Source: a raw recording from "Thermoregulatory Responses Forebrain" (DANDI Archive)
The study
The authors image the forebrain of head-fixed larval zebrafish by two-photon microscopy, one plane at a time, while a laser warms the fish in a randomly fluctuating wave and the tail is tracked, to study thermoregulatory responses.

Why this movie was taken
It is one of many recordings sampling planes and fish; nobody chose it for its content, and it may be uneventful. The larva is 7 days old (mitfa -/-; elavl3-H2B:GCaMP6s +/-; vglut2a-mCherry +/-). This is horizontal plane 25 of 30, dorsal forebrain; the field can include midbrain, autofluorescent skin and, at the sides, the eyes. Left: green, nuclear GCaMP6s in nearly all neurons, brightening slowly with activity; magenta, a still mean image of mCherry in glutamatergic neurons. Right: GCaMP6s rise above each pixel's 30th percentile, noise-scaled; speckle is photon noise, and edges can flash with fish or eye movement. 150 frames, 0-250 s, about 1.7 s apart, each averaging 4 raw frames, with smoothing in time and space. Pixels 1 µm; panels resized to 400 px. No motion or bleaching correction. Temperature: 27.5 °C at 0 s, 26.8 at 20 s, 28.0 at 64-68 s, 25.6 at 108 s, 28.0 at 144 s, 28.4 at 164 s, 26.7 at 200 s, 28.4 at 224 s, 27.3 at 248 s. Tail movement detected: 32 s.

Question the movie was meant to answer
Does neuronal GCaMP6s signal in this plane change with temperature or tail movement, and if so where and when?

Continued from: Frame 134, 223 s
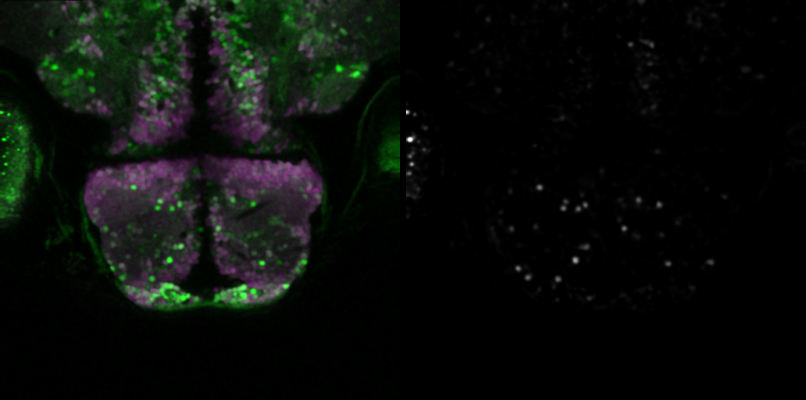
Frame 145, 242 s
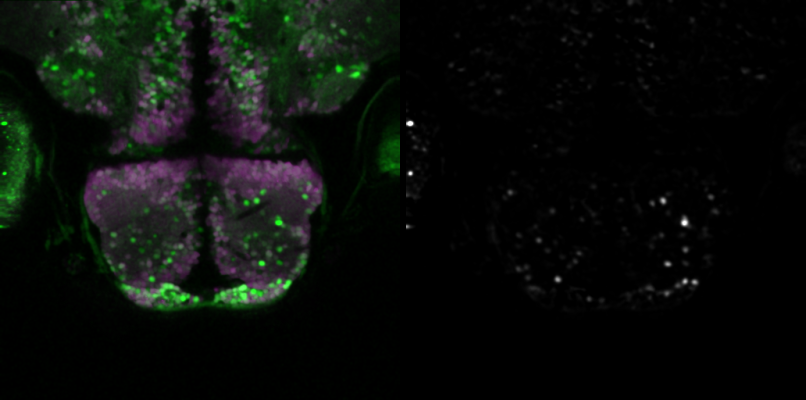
The telencephalon passes from its warm to its cooling pattern as the fish falls steadily from 28.4 to 26.8 °C. The posterior and near-midline warm-active nuclei, brightest in both lobes at 225-228 s, fade by about 235 s. In the lobe away from the dotted eye, the lateral streak condenses into a bright nucleus between 230 and 235 s and stays so to 242 s; the nucleus just anterior and posterior cells there join by 240-242 s, as do mid-lobe nuclei opposite. These are the cells that lit near 107 and 201 s. The exchange is slower than at 215-218 s, as expected if it follows this longer, slower fall, so spiking driven by cooling is likelier than drift, although a small shift may add to it. At 242 s anterolateral rim nuclei light up as both eyes change, so those may be displacement, with no swim detected.

The medial column away from the dotted eye gives its clearest warm-phase signal: more nuclei exceed baseline by 227-232 s, some seconds after the peak, then fade by 238-242 s. This fits slow nuclear calcium following a modest rise in firing. A warm response there is plausible, but the change is only several percent and overlaps with signs of movement.

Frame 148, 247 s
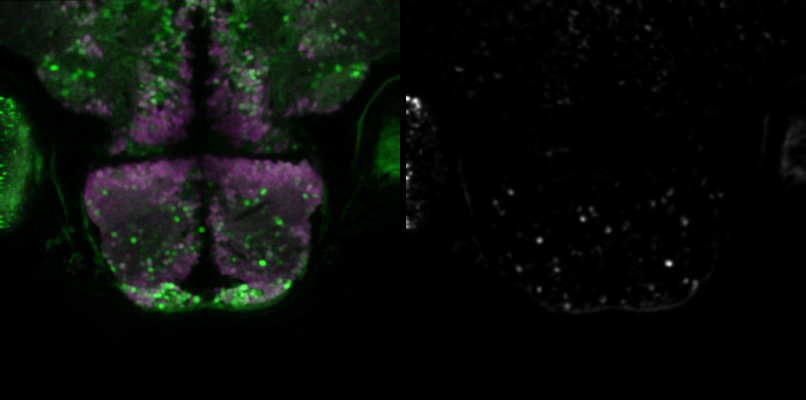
The cooling-active telencephalic neurons begin to fade as the fish turns from its 26.8 °C low back toward 27.3 °C. In the lobe away from the dotted eye, the bright lateral nucleus dims from 243 s and is much weaker by 247 s, with its anterior neighbour, as in earlier rewarmings. The anterolateral rim nuclei lit at 242 s also fade by 245 s. Skin outlines and the anterior rim strengthen and both eyes change over the same seconds, with no swim detected, so a depth shift probably contributes.

Not every cell follows. An anterior nucleus in that lobe brightens from 242 to 245 s and remains the brightest there, so spiking is likelier for it. Beside the dotted eye, three nuclei, one posteromedial, one more lateral and one at the midline, are bright at 245 s and persist to 247 s. The posteromedial and more lateral ones were also raised near the earlier lows, so they may be cooling cells that clear more slowly; the shift could explain the midline one.

The medial columns stay near speckle, consistent with their possible warm response having ended. The single swim of this recording, itself mixed with displacement, cannot establish movement coding.

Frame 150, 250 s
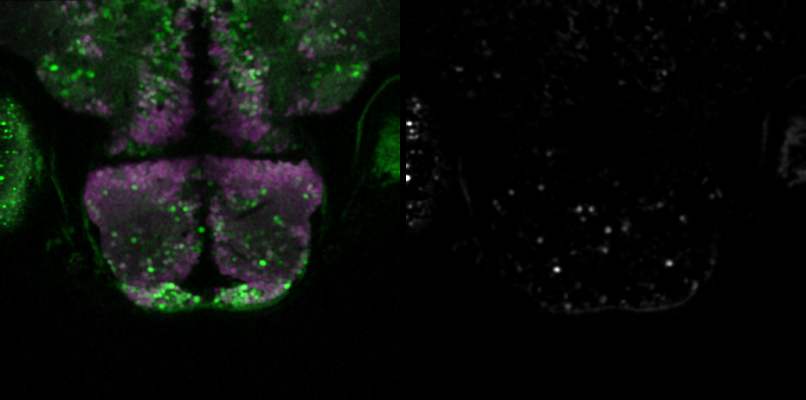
One anterior medial neuron in the lobe beside the dotted eye probably begins a bout of spiking as the recording ends, with the fish rewarming to about 27.3 °C. This nucleus, faint at 247 s, brightens sharply at 248 s and stays in place and bright at 250 s. A more posterior nucleus also appears and strengthens. Two near-midline neighbours rise, one of them the posteromedial cell that was raised in earlier warmings, while the nucleus next to them and the lateral one, both raised at the low, fade. That exchange fits warm-active cells starting as cooling-active cells stop. It is quick for H2B-GCaMP6s decay, and the dotted eye changes too, so a small depth shift may contribute.

The midline nucleus persists. In the opposite lobe, the bright anterior nucleus dims gradually in place, as calcium clearance would predict. A few nuclei in the medial columns flicker near speckle, so this small rewarming brings no clear recruitment there.

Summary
Skin temperature signals probably reach this forebrain through trigeminal and hindbrain pathways, as other larval zebrafish work on warming suggests. Spiking lets calcium build up in nuclei, and H2B-GCaMP6s reports it over seconds. Most telencephalic neurons stayed quiet, and many active ones fired in staggered bouts unrelated to heat. Within this, two sparse, bilateral sets alternated with temperature. A cooling set of about ten mid-lobe and lateral neurons lit together at 91, 99-111, 198-203 and 238-245 s, during the larger falls; its most sensitive members also lit in small dips (76, 154, 186, 216 s). A warm set near the inner border of the vglut2a-rich posterior rim and nearer the midline was raised near 133, 164, 181, 210 and 226 s, weakly near earlier warm peaks. After the 32 s swim, medial neurons brightened near 39 s while the tissue was still displaced. The lobes also shifted by fractions of a micrometre with eye movements. Behind the gap, the medial columns changed only weakly.

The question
Yes for temperature, in a small part of the telencephalon. With slow drifts removed, 18 of 116 active telencephalic nuclei follow temperature inversely (correlation below -0.4, delay about 2 s), against at most 6 when the temperature trace is shifted in time; 8 follow it directly, for which the margin is smaller. Cooling cells were silent by 117 s while the fish stayed at 26.1 °C, so they seem to report falling temperature rather than cold. Temperature-locked nuclei also exceed chance in three other fish, one with a similar plane. One caution is that the brain moves by about 0.1 µm per °C along its axis in all four fish, and a matching depth shift could mimic some exchanges; the silence at 117 s, with tissue little moved, and the restriction to a few nuclei argue against this as the main cause. The medial column away from the dotted eye changes by a few percent about 6 s after temperature, so a warm response there is tentative. One swim, mixed with displacement, cannot establish a movement response.

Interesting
First, cooling cells respond weakly to the slow drift to 26.8 °C near 20 s but strongly to the quick drop to 26.7 °C at 200 s. They may compute the rate of cooling or adapt to cold. I am fairly sure of the pattern, less of the mechanism. Steps and ramps of different speed, with a calcium-insensitive nuclear marker to exclude depth shifts, would test it.

Second, the posterior vglut2a-rich rim is quiet: it holds about a quarter of detected telencephalic nuclei but only 1 of the 40 most active. Active cells elsewhere carry as much mCherry as their neighbours, so this is not simply glutamatergic identity; rim neurons may be less mature. The pattern is clear, the cause a guess. Maturation markers with per-cell scoring would test it.

Third, changes in the eyes go with changes in the telencephalic image throughout (correlation 0.67), mostly without a detected swim. Larvae alternate gaze spontaneously about every 12 s [PMC5608914]. Eye movements may drag the brain, or some neurons may carry eye-related signals. The co-occurrence is firm; neural coding is a guess. Eye tracking, then paralysis, could separate these.

